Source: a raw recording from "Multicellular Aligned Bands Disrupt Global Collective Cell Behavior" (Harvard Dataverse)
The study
The authors confine primary pig aortic valve interstitial cells (cell type inferred from the paper; files are unlabelled) to microcontact-printed circular collagen islands, nominally 400 µm across, on polyacrylamide gels of about 20 kPa, and study how the cells behave as a group.

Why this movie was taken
It is one of many untreated islands (standard medium, DMEM with 10% FBS) imaged about daily over culture days 1-4, so that islands can be compared; separate experiments used time-lapse or calcium depletion. Single panel, 10x phase contrast in grey, no fluorescence shown; about 1 µm per pixel (inferred). Four frames: day 1 (0.0 h, about 24 h after seeding), day 2 (27.5 h), day 3 (50.8 h), day 4 (80.1 h). Per the paper, medium was changed every 48 h and a caspase dye (not shown) was added before imaging. Single cells cannot be followed between frames. The island was relocated and cropped each day, so focus, contrast and position vary; black margins are outside the camera field. Each frame was divided by its smoothed background, then given one fixed contrast.

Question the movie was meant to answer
How, if at all, do the arrangement and shape of cells on a confined island change over days in culture?

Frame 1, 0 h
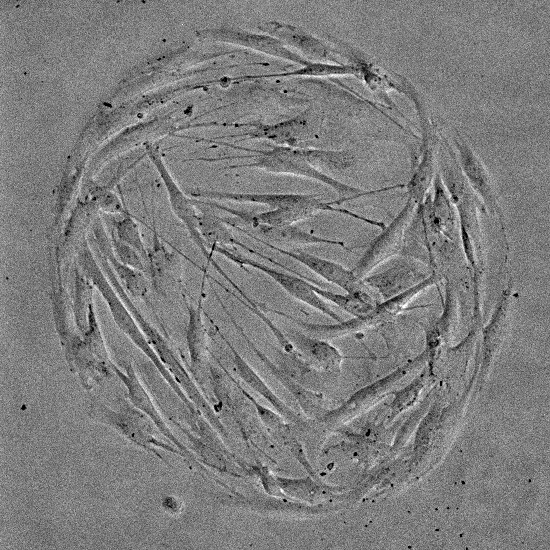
Valve interstitial cells are the fibroblast-like cells that build and maintain the aortic valve leaflet's matrix. Here, probably from pig, they sit on a disc of collagen printed on a gel of about 20 kPa. In cells of this type, integrins grip the collagen and actomyosin pulls against it, while the bare gel outside offers little to hold. The boundary therefore confines the group, and the cells can sense one another by contact and through shared tension. The experiment asks whether confinement, crowding and contractility reorganise the group over four days.

About a day after seeding, the cells have attached, spread and polarised. Most are long spindles with thin processes, some reaching neighbours, and bare gaps remain between them, so the layer is not yet confluent. Order is already strongest at the rim, where cells bend along the adhesive border and form a nearly continuous circumferential band. Inside, neighbours align in local groups, but the groups disagree: those in the upper middle run across the island, while those toward the lower left run diagonally and some end against the rim band. Probably the edge guides the outer cells, while interior cells align mainly with their neighbours. A single frame cannot show who is moving or pulling.

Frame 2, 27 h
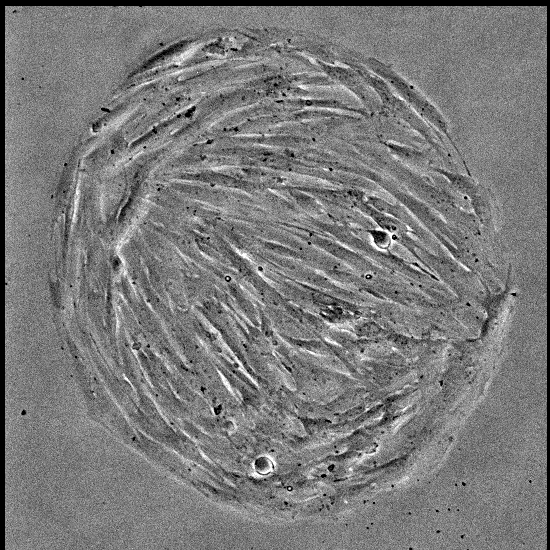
The cells have closed most of the gaps and now form a nearly confluent sheet in which neighbours share direction over much longer distances. Serum-driven division, further spreading or both could explain this; daily frames cannot separate them. Crowding probably leaves elongated cells little room except side by side, so the earlier disagreeing groups have merged into broad streams.

The rim band persists, especially along the left and upper edges, so the boundary still guides the outer cells. Interior cells fan out from beside the left rim, where many end against a crosswise ridge, and the upper streams converge near the right edge. Rim and interior orders cannot match everywhere, so mismatch is concentrated at these sites, resembling nematic defects. The ridge may be a thickened, tensed cell band, but force is not measured. Two rounded cells, one right of centre and one near the bottom, could be dividing, detaching or dying.

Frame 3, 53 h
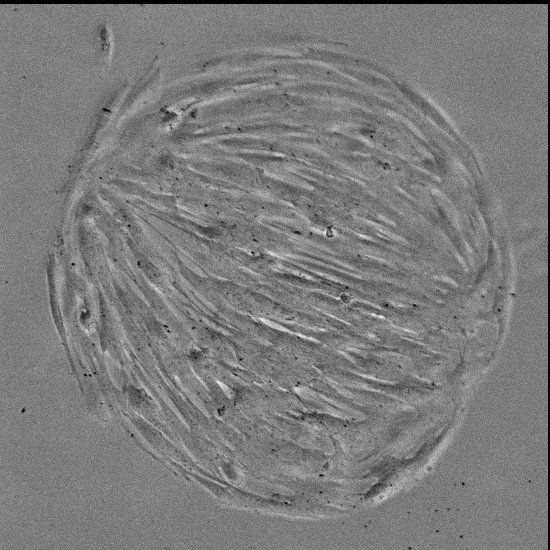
The cells have settled into a simpler, longer-range order: nearly all interior cells now lie in one family of gently curved streams crossing the island, flanked by rim cells that still follow the border. The crosswise ridge inside the left rim is gone, and the fan now converges close to the upper-left border. The opposing mismatch remains on the lower right, where streams meet the rim band. This resembles a confined nematic with two defects near opposite edges, an arrangement that reduces bending among neighbours and is known from other spindle-shaped cells in small discs (PMC8767198). Cell migration, turning and added crowding could all contribute, and the ridge may have dispersed or merged with the rim.

Along the top margin, next to the upper-left focus, the sheet has drawn in by up to about 25 µm, leaving bare ground that cells covered a day earlier. A few tangential cells stand out beside this gap, but their tips only reach the earlier border, so they are holding ground rather than crossing it. Contractile tension, local detachment or cells moving inward could each explain the retreat. One apparent cell lies well off the island. The two large rounded cells are no longer evident, but their fate is unknown.

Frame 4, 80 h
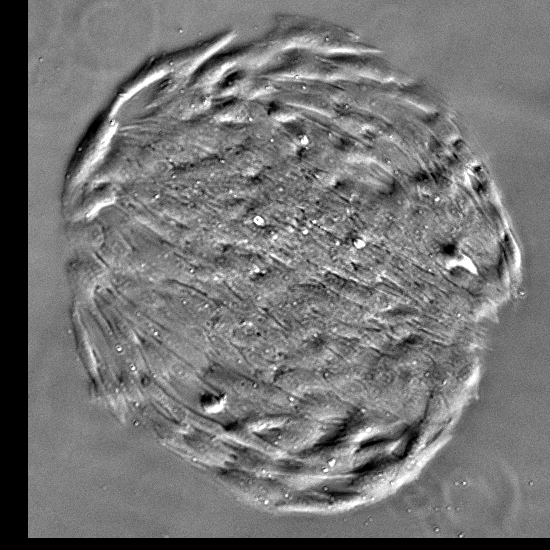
The cells have kept the layout they settled into: fine streams still cross the island along the same axis, flanked by two rim arcs. A stable two-defect pattern would do this, although the left-hand fan has lost its single sharp focus. Its lower streams now gather about 100 µm farther down the left border, while others end higher up.

The margin has become more uneven. Cells again occupy much of the upper-left and top border they had left bare. Thick, raised-looking bands follow the upper left, top and lower right, possibly from cells piling up, contracting together or both. Focus and contrast have changed, however, so much of the relief may be optical. The bands break near the two stream ends: thin, flattened cells fill the left break, while the right edge is ragged and has withdrawn about 25-30 µm. Detached fibroblast sheets shrink most along the direction in which their cells align (PMC13274700), so pull along the streams could have helped draw this edge in; local detachment is another possibility.

Interior spindles are harder to separate, consistent with crowding or overlap. The off-island cell is gone. Two prominent bodies, right of centre and lower left, could be rounded cells or small mounds.

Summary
The valve interstitial cells gripped a collagen disc whose edge confined them. The boundary probably steers rim cells while crowding and contact align interior neighbours; tension may contribute but was not measured. At 0 h, separate spindles with gaps between them formed a circumferential rim and interior groups that disagreed in direction. By 27 h they had become a nearly confluent sheet, through division, spreading or both. Broad streams ran between a crosswise ridge inside the left rim and a convergence at the right edge. By 53 h the ridge was gone. Streams crossed almost the whole interior, flanked by rim arcs, with mismatch concentrated near opposite edges, as in a confined nematic with two defects. The top margin had drawn in by up to about 25 µm, leaving a few cells standing at the earlier border. At 80 h the stream layout remained and cells had re-covered much of that margin, but the left focus had spread, the rim looked uneven and raised, and the right edge had withdrawn about 25-30 µm. Changed focus and contrast may exaggerate the relief, but not the shift of the edge.

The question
The movie partly answers the question. For this island, arrangement clearly changes: cells go from locally aligned groups with gaps (0 h) to a nearly confluent sheet of longer streams (27 h), then to one dominant family across the interior (53 h), largely retained at 80 h. An interior order score (0 random, 1 parallel) rises from about 0.4 to 0.8 to 0.9 over the first three days; changed optics make the 80 h score unreliable. Three sister untreated islands also gain interior order between 0 and 53 h, so the trend is not unique to this one. The rim stays circumferential over most of its length but its outline becomes less regular; whether it thickens is uncertain. Shape is answered less well. Cells are already elongated at 0 h and still look elongated at 53 h; at 80 h their outlines are too indistinct to judge. Daily sampling without tracking or force measurement cannot show what drives the change.

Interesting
1. The right-hand stream end stays in the same region from 27 h, and the edge there is indented at 80 h. One of three sister islands also has a notch at a stream end at 80 h. Aligned cells may concentrate traction and pull the margin inward. The co-location is clear here, the cause uncertain. Traction microscopy with hourly imaging, with and without a myosin inhibitor, would test it.

2. The average interior direction is within about 10 degrees of its 0 h value at every later visit, judging 80 h by the finest lines. Early neighbours may bias the later pattern, though chance is possible: between 0 and 80 h the average shifts by some 15-30 degrees in two sister islands and by over 30 in the third. Confidence is low. Comparing day-1 and day-4 orientation across many islands, or seeding on briefly grooved starting patterns, would test this.

3. The top and upper-left margin, from which part of the sheet had withdrawn at 53 h, is largely re-covered and carries a thick-looking band at 80 h. Cells may have re-spread over the collagen, then bundled into a contractile cable or piled up. Confidence is moderate for the retreat and return, low for the mechanism. Hourly imaging would show the return, confocal stacks of nuclei and actin would separate cable from pile, and laser cutting would test tension.

